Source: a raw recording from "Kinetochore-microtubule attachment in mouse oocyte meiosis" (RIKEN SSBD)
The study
The authors ask how the stability of kinetochore-microtubule attachments is regulated in space and time during meiosis I in mouse oocytes.

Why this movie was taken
It is one of several recordings of oocytes expressing an outer and an inner kinetochore marker, covering early meiosis I, about 5-6 h into meiosis I, and meiosis II; this one is in the "first 5 h" folder. Left panel: confocal fluorescence, with Hec1-mEGFP (outer kinetochore) in green and tdTomato-CENP-C (inner kinetochore) in magenta. Right panel: transmitted light, middle plane only. "Nuf" in the file name is unexplained; it may mean co-expressed Nuf2. No drug treatment is stated. There are 16 frames about 19.5 min apart, from 0 to 292.1 min; 6 are missing and black. The stage at the first frame is not recorded. The field is 27 µm (0.060 µm per pixel). Fluorescence is a maximum projection of 17 planes 1.5 µm apart, so depth is lost and objects at different heights can overlap. Whole-field jumps are probably microscope re-centring. Images are smoothed (gamma 0.8) with one fixed contrast per channel; a weak channel can show mostly background, and bleaching is uncorrected.

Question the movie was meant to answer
Where are the inner and outer kinetochore markers relative to each other, and do their positions, spacing and intensity change during the recorded hours?

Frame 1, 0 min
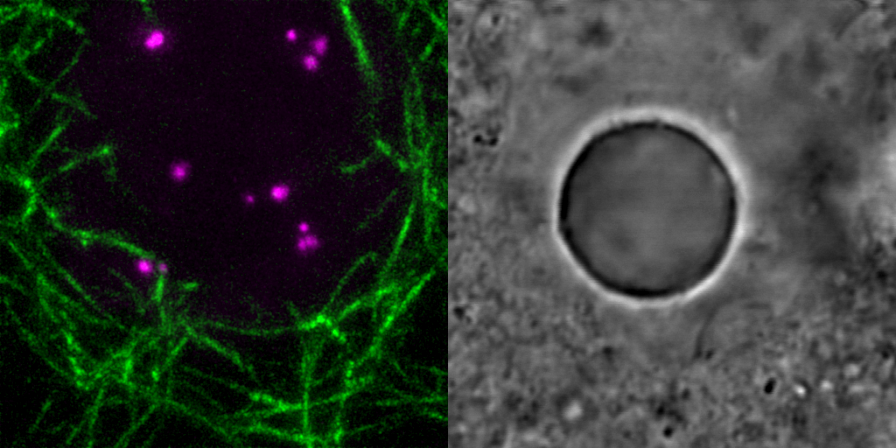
A mouse oocyte entering meiosis I must attach 20 bivalents, each a pair of homologous chromosomes with fused sister kinetochores facing opposite ways, to a spindle built without centrioles. CENP-C sits at the inner kinetochore on the centromere. Hec1, working with Nuf2 in the Ndc80 complex, binds microtubules at the outer kinetochore. The movie asks how these layers sit relative to each other as attachments form over the first hours.

The oocyte is still at the germinal vesicle stage, with its nucleus apparently intact. The smooth sphere about 11 µm across is the nucleolus, and a wider filament-free zone around it marks the nucleus. CENP-C already marks centromeres inside, in about a dozen single or grouped spots, far fewer than the 40 expected, so many centromeres are probably clustered. Some overlie the nucleolus, but the projection cannot show whether they touch it.

Hec1 is not detectably enriched at these centromeres. It decorates a cytoplasmic meshwork, most likely interphase-like microtubules, that stops around the nucleus. Probably the nuclear envelope keeps it out, and expressed Hec1, perhaps with Nuf2, binds the lattice directly. Inner-to-outer spacing therefore cannot be measured yet; envelope breakdown should let Hec1 reach the kinetochores.

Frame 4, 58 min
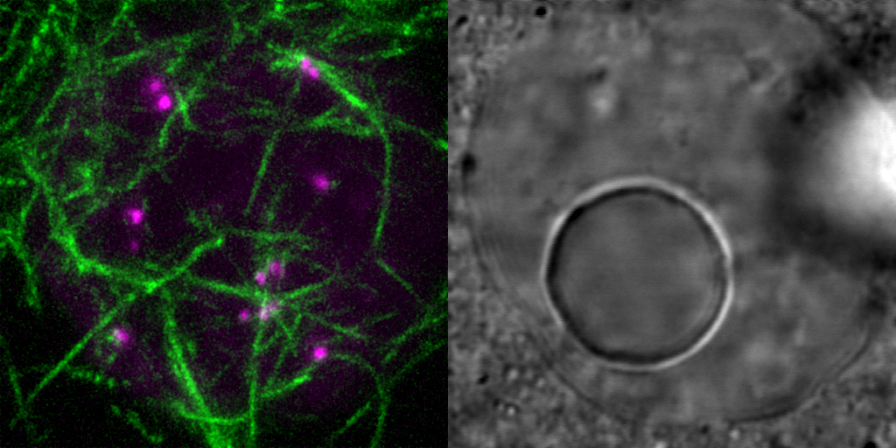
The oocyte is still held at the germinal vesicle stage after almost an hour. Its nuclear envelope shows as a thin, continuous-looking curve along much of a nucleus about 25 µm wide, and the nucleolus remains round, smooth and about 11 µm across. A diffuse pool of CENP-C still fills the nucleus and stops sharply at this boundary, so the envelope is holding nuclear protein in and the chromosomes have not yet been exposed to the cytoplasm. CENP-C also still marks about a dozen scattered spots, so the centromeres remain grouped, though their arrangement differs after the nucleus moved or turned, or the field was re-centred.

Hec1-decorated filaments now cross the nuclear area. With the envelope apparently intact, they most likely run over or under the nucleus and are flattened onto it by the projection. At 0 min the filament-free zone matched the CENP-C-filled nucleus closely, so either the imaged depth has shifted or filaments have since been rearranged over the nuclear surface.

A few CENP-C spots overlap Hec1 signal, but most have no matching Hec1 focus, so this is not convincing outer-kinetochore loading or attachment.

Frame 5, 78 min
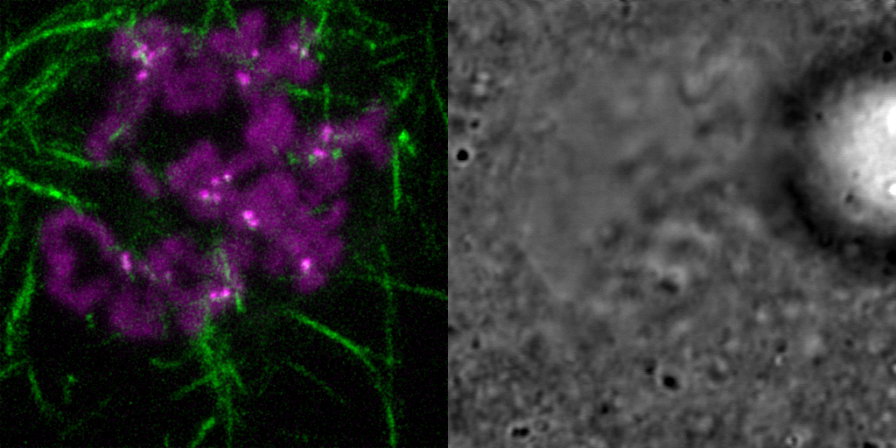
The oocyte has resumed meiosis: its nuclear envelope broke down within this 20-minute interval. The curved nuclear boundary and the nucleolus are both gone, leaving a smooth, granule-poor patch of former nucleoplasm, and the diffuse CENP-C that filled the nucleus at 58 min has disappeared. Rising CDK1 activity normally drives this disassembly.

CENP-C now coats whole chromosomes as well as marking centromeres, revealing thick, condensed bodies, one apparently ring-shaped. The free nuclear pool has probably partly bound to chromatin and partly dispersed into the cytoplasm, so only the bright spots should be read as inner kinetochores. The chromosomes remain scattered over roughly 20 µm, with no bipolar spindle or aligned plate.

Hec1 can now reach them. It overlaps or flanks several CENP-C spots as small foci and short streaks, consistent with early outer-kinetochore loading, while other spots show little. Streaks may instead be Hec1-coated microtubules entering the chromosome area, so attachment is not established. The surrounding Hec1-decorated network looks sparser, perhaps through microtubule reorganisation, though a focus shift could contribute.

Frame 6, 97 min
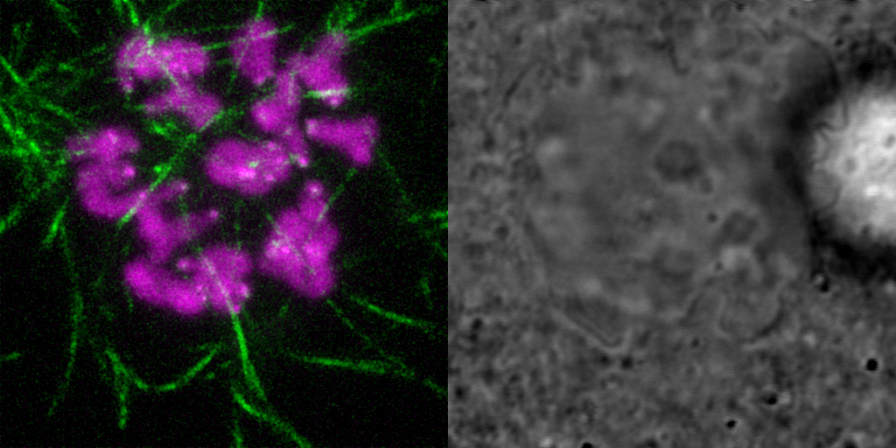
The chromosomes have condensed into compact, sharper-edged bodies, and Hec1-decorated filaments, probably microtubule bundles, now run among them. The chromosomes still lie scattered over nearly 20 µm, with no bipolar spindle or plate, consistent with early prometaphase.

CENP-C is much brighter along whole chromosomes, probably from tighter chromatin packing plus more surplus protein binding there. Centromeric spots now stand out less against this coat, which need not mean inner kinetochores lost CENP-C. Several sit at the tips of narrow chromosome projections, as expected for telocentric mouse chromosomes.

Hec1 touches or flanks some of these spots, but most of its signal is filamentous. One long bundle spans a gap between chromosomes and others cross chromosome bodies, so lateral contacts are plausible. The projection cannot distinguish contact from overlap or establish end-on attachment.

Thin, wavy outlines around the clear nucleoplasmic patch are probably envelope remnants still standing near the former nuclear edge, so the envelope's membranes had probably not vanished completely at 78 min.

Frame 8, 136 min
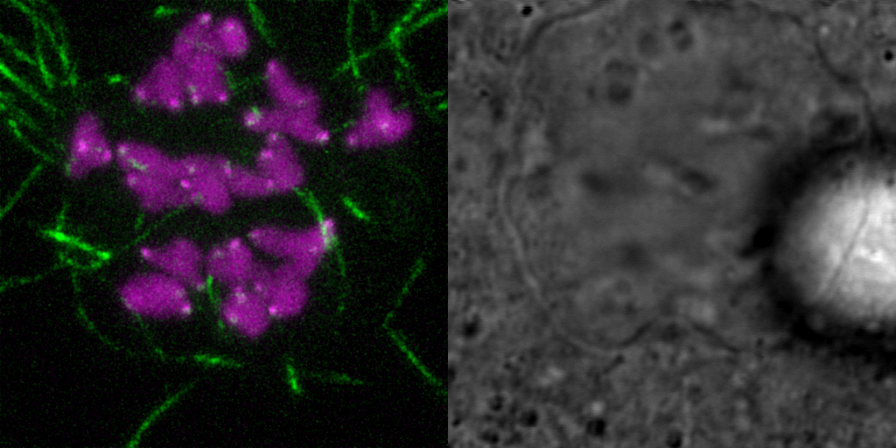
The oocyte is still in early prometaphase about an hour after envelope breakdown: bivalents have gathered into a few clumps, but remain spread over about 20 µm with no plate or two-poled spindle. Slow assembly is expected without centrioles.

CENP-C spots stand out better against the chromatin coat, many at chromosome tips and edges. More of them now coincide with Hec1 puncta, strengthening the case for outer-kinetochore loading, though no consistent inner-to-outer spacing can be read.

Fewer long Hec1-decorated filaments cross the chromosomes than at 97 min; most surround them. Bundles may have been reorganised, or may have moved out of the imaged depth. One curved filament meets a Hec1-bright chromosome tip, a plausible contact but not proof of end-on attachment.

A wavy membrane outline still encloses roughly the former nuclear area. Some filaments follow a similar curve, so these membranes may still restrict microtubule entry even though Hec1 gets in, both to centromeres and as a faint haze among the chromosomes.

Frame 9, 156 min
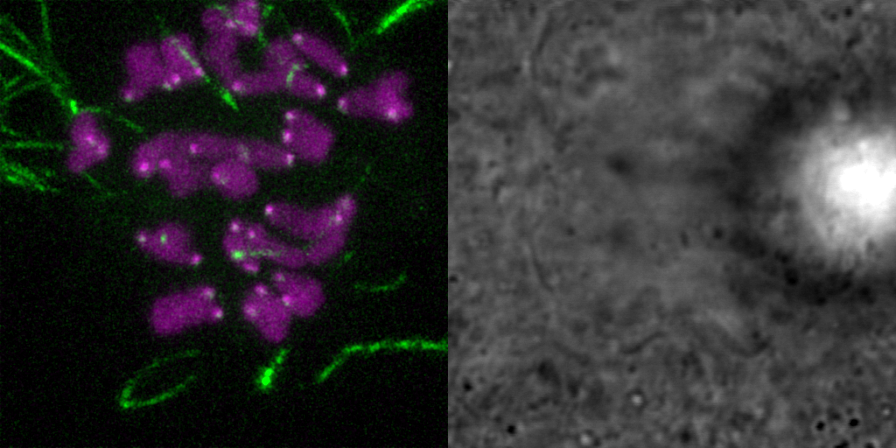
The oocyte is still in early prometaphase and shows no progress toward a bipolar spindle. Its chromosomes span about 20 µm and largely keep the layout of 136 min: the upper and middle groupings persist, while the lower clump now resolves into more separate bodies. Such limited movement over 20 minutes suggests that no strong common pull is yet sorting the bivalents.

CENP-C spots now stand out at chromosome tips and edges. One isolated body, perhaps a single bivalent, has spots at opposite ends about 3 µm apart, as expected if they mark homologous centromeres. That geometry alone does not show tension. Many spots overlap weak Hec1 signal, but no consistent inner-to-outer offset is visible.

Hec1-decorated filaments have been rearranged: thick, curved bundles, one looped, lie outside the chromosome group, and a few shorter ones cross or run along chromosomes. Several converge on a bright focus beside the outermost chromosome, possibly a small microtubule-organising centre or simply crossing bundles. Contacts there may be lateral; end-on attachment remains unproven.

The membrane outline is now fainter and broken, consistent with continuing dispersal of remnants, though a focus change could also hide it.

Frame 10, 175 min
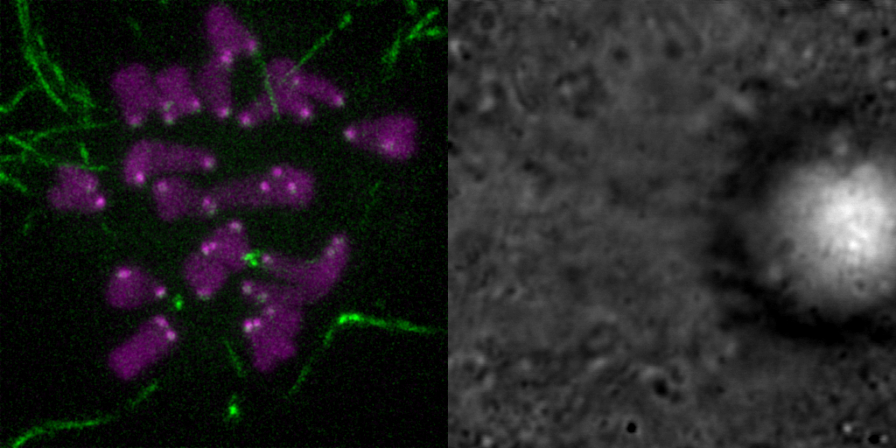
The oocyte remains in early prometaphase, nearly 100 minutes after envelope breakdown was first seen, with bivalents over about 20 µm and no plate or bipolar spindle. Their overall layout is still much as at 156 min; some have moved or turned, but not towards a common axis. Many CENP-C spots overlap weak Hec1 signal, still without a consistent offset, so the outer layer is probably loaded while stable two-sided attachment remains unproven. The candidate bivalent's end spots are now about 2.5 µm apart; a tilt in depth could explain the shortening.

Hec1-decorated microtubules are still being reorganised. The loop is gone and the filament along a lower chromosome has faded to a trace, while compact Hec1 foci lie between chromosomes with no matching CENP-C spot. They may be small microtubule-organising centres or short bundles seen end-on. Tips of two lower chromosomes face one focus, but no connecting fibre is visible.

Beside the outermost chromosome the bright convergence has loosened into a few filaments and a short rod that still meet along its edge, so lateral contact persists there but a lasting organising centre is less likely. The membrane outline is no longer traceable, consistent with further dispersal or a focus change.

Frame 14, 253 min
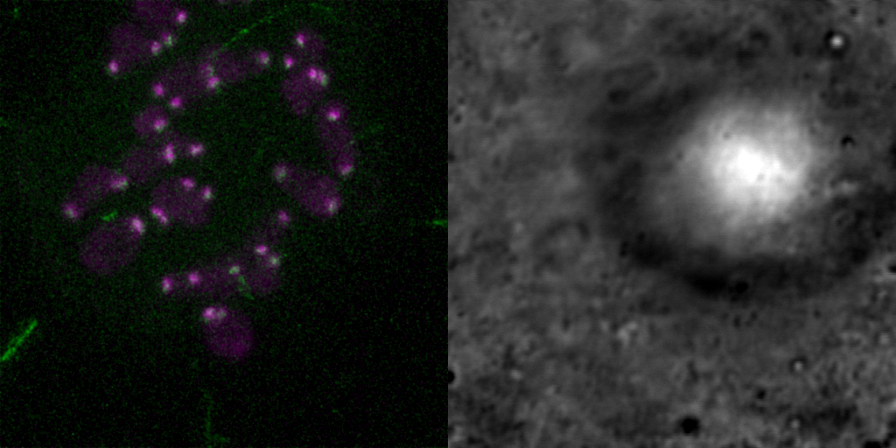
The oocyte has rearranged its bivalents around a largely chromosome-free centre, about three hours after envelope breakdown. In other mouse oocytes, chromosomes congress over the surface of a still-spherical spindle into a similar ring, the prometaphase belt, before they align (PMC12457643). That is probably happening here, though the ring is irregular, 17-20 µm across and cut by the field edge, and skipped frames hide its formation. A faint Hec1 haze fills the ring's centre and a broad region around it. It may be weakly coated spindle microtubules, or free Hec1 in granule-poor space; no poles or plate can be seen.

CENP-C now marks over 30 resolved spots, nearer the expected 40. Several bodies carry spots at opposite ends about 3.5 µm apart, consistent with homologous centromeres pulled apart. Their axes still point in different directions, so common biorientation is not established. Nearly every spot has a Hec1 focus, clearer evidence of outer-kinetochore loading. Most foci are displaced the same way, by about 0.13 µm, whichever way the centromere faces, so this is probably channel misalignment rather than kinetochore geometry.

Few long Hec1-decorated filaments remain; one faint arc follows the upper chromosomes. The chromatin CENP-C coat has dimmed by about half since 175 min while centromeric spots stand out as strongly as before. Bleaching alone would dim both, so surplus CENP-C has probably left the chromosome arms.

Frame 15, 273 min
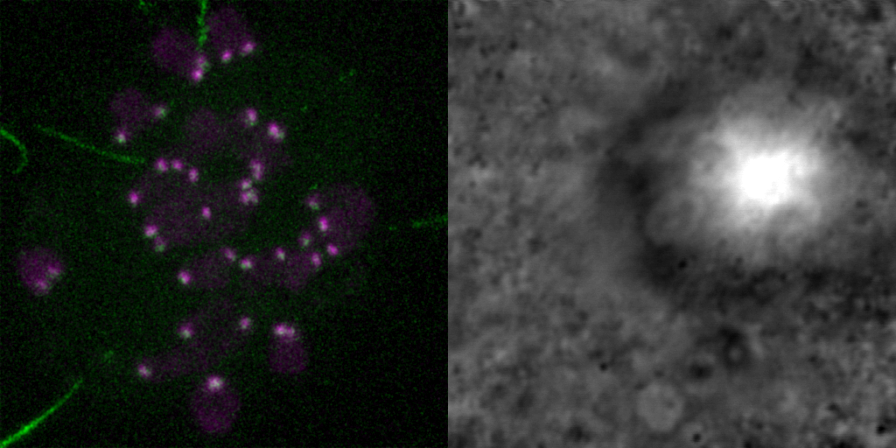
The oocyte is in later prometaphase, over three hours after envelope breakdown, and its central bivalents may have begun to stretch. The open ring is gone: chromosomes now occupy its middle, where CENP-C spots on either side lie about 5-7 µm apart across dim, continuous chromatin, wider than the 3.5 µm pairs at 253 min. Overlapping bivalents could mimic this, and the possible axes differ, so shared biorientation is not established. In other mouse oocytes, bivalents that move into the inner part of the spindle stretch earlier than those left outside (PMC12457643), so entry into the middle fits a belt that is now filling in. There is no plate; several bodies lie outside, one about 7 µm from the main group.

About 37 CENP-C spots are resolved, all with nearby Hec1, so the outer layer persists. Apart from the shared channel offset, Hec1 shows no consistent outward direction. The isolated body and two lower ones carry their spots on the side facing the group, perhaps because both homologs face the same way, though viewing angle could mimic this.

Hec1-decorated bundles are again conspicuous around the chromosomes, so Hec1 had not permanently lost its microtubule tracks. One bundle leads to a Hec1-bearing centromere at the upper edge, a plausible end-on contact. The faint Hec1 haze still surrounds the chromosomes as a broad, only slightly elongated region, with no poles resolved.

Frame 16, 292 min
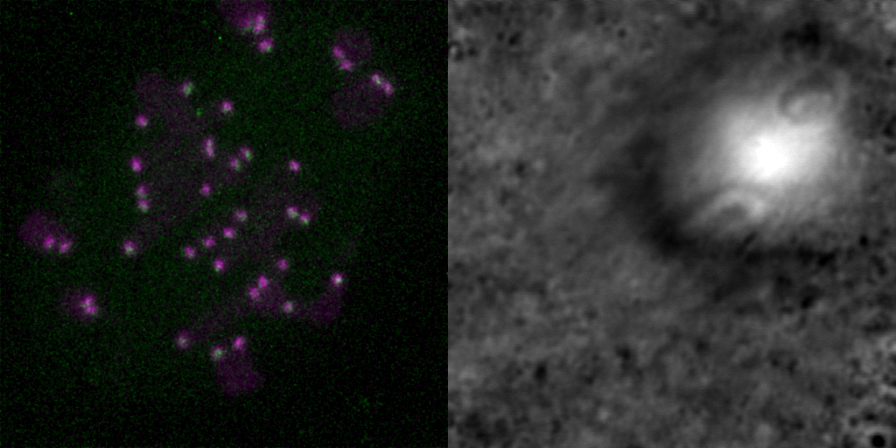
The oocyte has probably begun bi-orienting its central bivalents on a lengthening spindle, 3.6-3.9 hours after envelope breakdown. Several now look stretched roughly along one diagonal, with thin, dim chromatin joining CENP-C spots about 5-6 µm apart, and neighbouring centromeres form roughly facing rows. The faint Hec1 haze has lengthened along the same diagonal, to about 27 by 16 µm from roughly 24 by 18 µm at 273 min, as expected if a near-spherical spindle is elongating and pulling homologs apart. The timing fits other mouse oocytes, which reach a stable bipolar spindle about 3.4 h after breakdown (PMC7253481). The haze may be weakly coated spindle microtubules, or free Hec1 in the granule-poor space the spindle occupies. Anaphase is unlikely because chromatin still spans the rows, though projection leaves individual pairings uncertain.

At least five bodies remain outside, mostly toward the two ends of that diagonal, compact and with paired spots close together. These are probably bivalents not yet under two-sided tension, perhaps near the poles. There is no tight metaphase plate.

Hec1 persists at CENP-C spots, but its long bundles are gone again, so they were not the fibres holding this arrangement. Once the shared channel offset is removed, Hec1 leans poleward by only about 0.04 µm on average, too little and too variable to show a dependable change in inner-to-outer spacing.

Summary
In meiosis I, a mouse oocyte must attach each bivalent's homologous centromeres to opposite sides of a spindle built without centrioles. Until at least 58 min, this oocyte was at the germinal vesicle stage: CENP-C filled the nucleus and marked grouped centromeres, while Hec1 decorated cytoplasmic filaments, probably microtubules. By 78 min the envelope had broken down, CENP-C also coated condensing chromosomes, and Hec1 appeared beside some centromeres. From 97 to 175 min, bivalents condensed and shifted only modestly without aligning, while Hec1-decorated bundles formed and dispersed around them, consistent with slow acentriolar assembly. At 253 min, bivalents formed a rough ring, probably a prometaphase belt, around a centre filled with faint Hec1 haze. By 273 min chromosomes had entered the middle, where some may already have been stretched. At 292 min, 3.6-3.9 h after breakdown, central bivalents were stretched along a diagonal and the haze had elongated with them, probably marking biorientation on a lengthening spindle. Several remained outside; neither a tight metaphase plate nor anaphase was seen.

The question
Partly. The oocyte loads Hec1 onto centromeres after envelope breakdown: none is clearly enriched there at 0 min, some at 78 min, most of the brightest CENP-C spots by 136 min, and nearly all at 253-292 min. Spacing between CENP-C spots on candidate bivalents grows from about 2.5-3.5 µm (156-253 min) to about 5-7 µm (273-292 min), suggesting stretch between homologs, though pairings are uncertain. The Hec1-to-CENP-C spacing within each kinetochore is not reliably answered. Most of the apparent offset is a shared shift of about 0.13 µm, probably channel misalignment; what remains has no outward direction at 253-273 min and a weak poleward lean of about 0.04 µm at 292 min, near the noise, with depth lost. For intensity, centromeric CENP-C stands out about equally from 97 to 292 min and local Hec1 is roughly level from 136 min, while the chromatin CENP-C coat falls several-fold. Bleaching is uncorrected and six frames are missing, so absolute amounts are unknown.

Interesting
1. Hec1 decorates long filaments around the nucleus and early chromosomes, but few or none at 253 and 292 min, despite returning at 273 min. Excess Hec1 may bind microtubule lattices under changing phosphorylation, or the bundles may leave the imaged depth. Identity fairly likely; cause uncertain. Test with a tubulin dye, lower expression and phospho-mutant Hec1. The dye would also show whether the late haze is spindle-bound Hec1.

2. At 292 min, outlying compact bivalents keep paired centromeres close together, while central ones are stretched. Both homologs may be attached to one pole. Moderate to low confidence, given projection. Test with 3D tracking, a pole marker and cold-stable microtubule staining, following whether they later congress.

3. CENP-C coats chromosome arms after envelope breakdown, most strongly at 97 min, then dims four- to fivefold by 253 min while centromeric spots hold up; another oocyte of the series does the same. Bleaching alone would dim both, so surplus protein is probably released from arms, perhaps with some added at centromeres. The selective loss is fairly clear; its cause is uncertain. Test with endogenous CENP-C staining, a dose series, FRAP and a bleaching control.

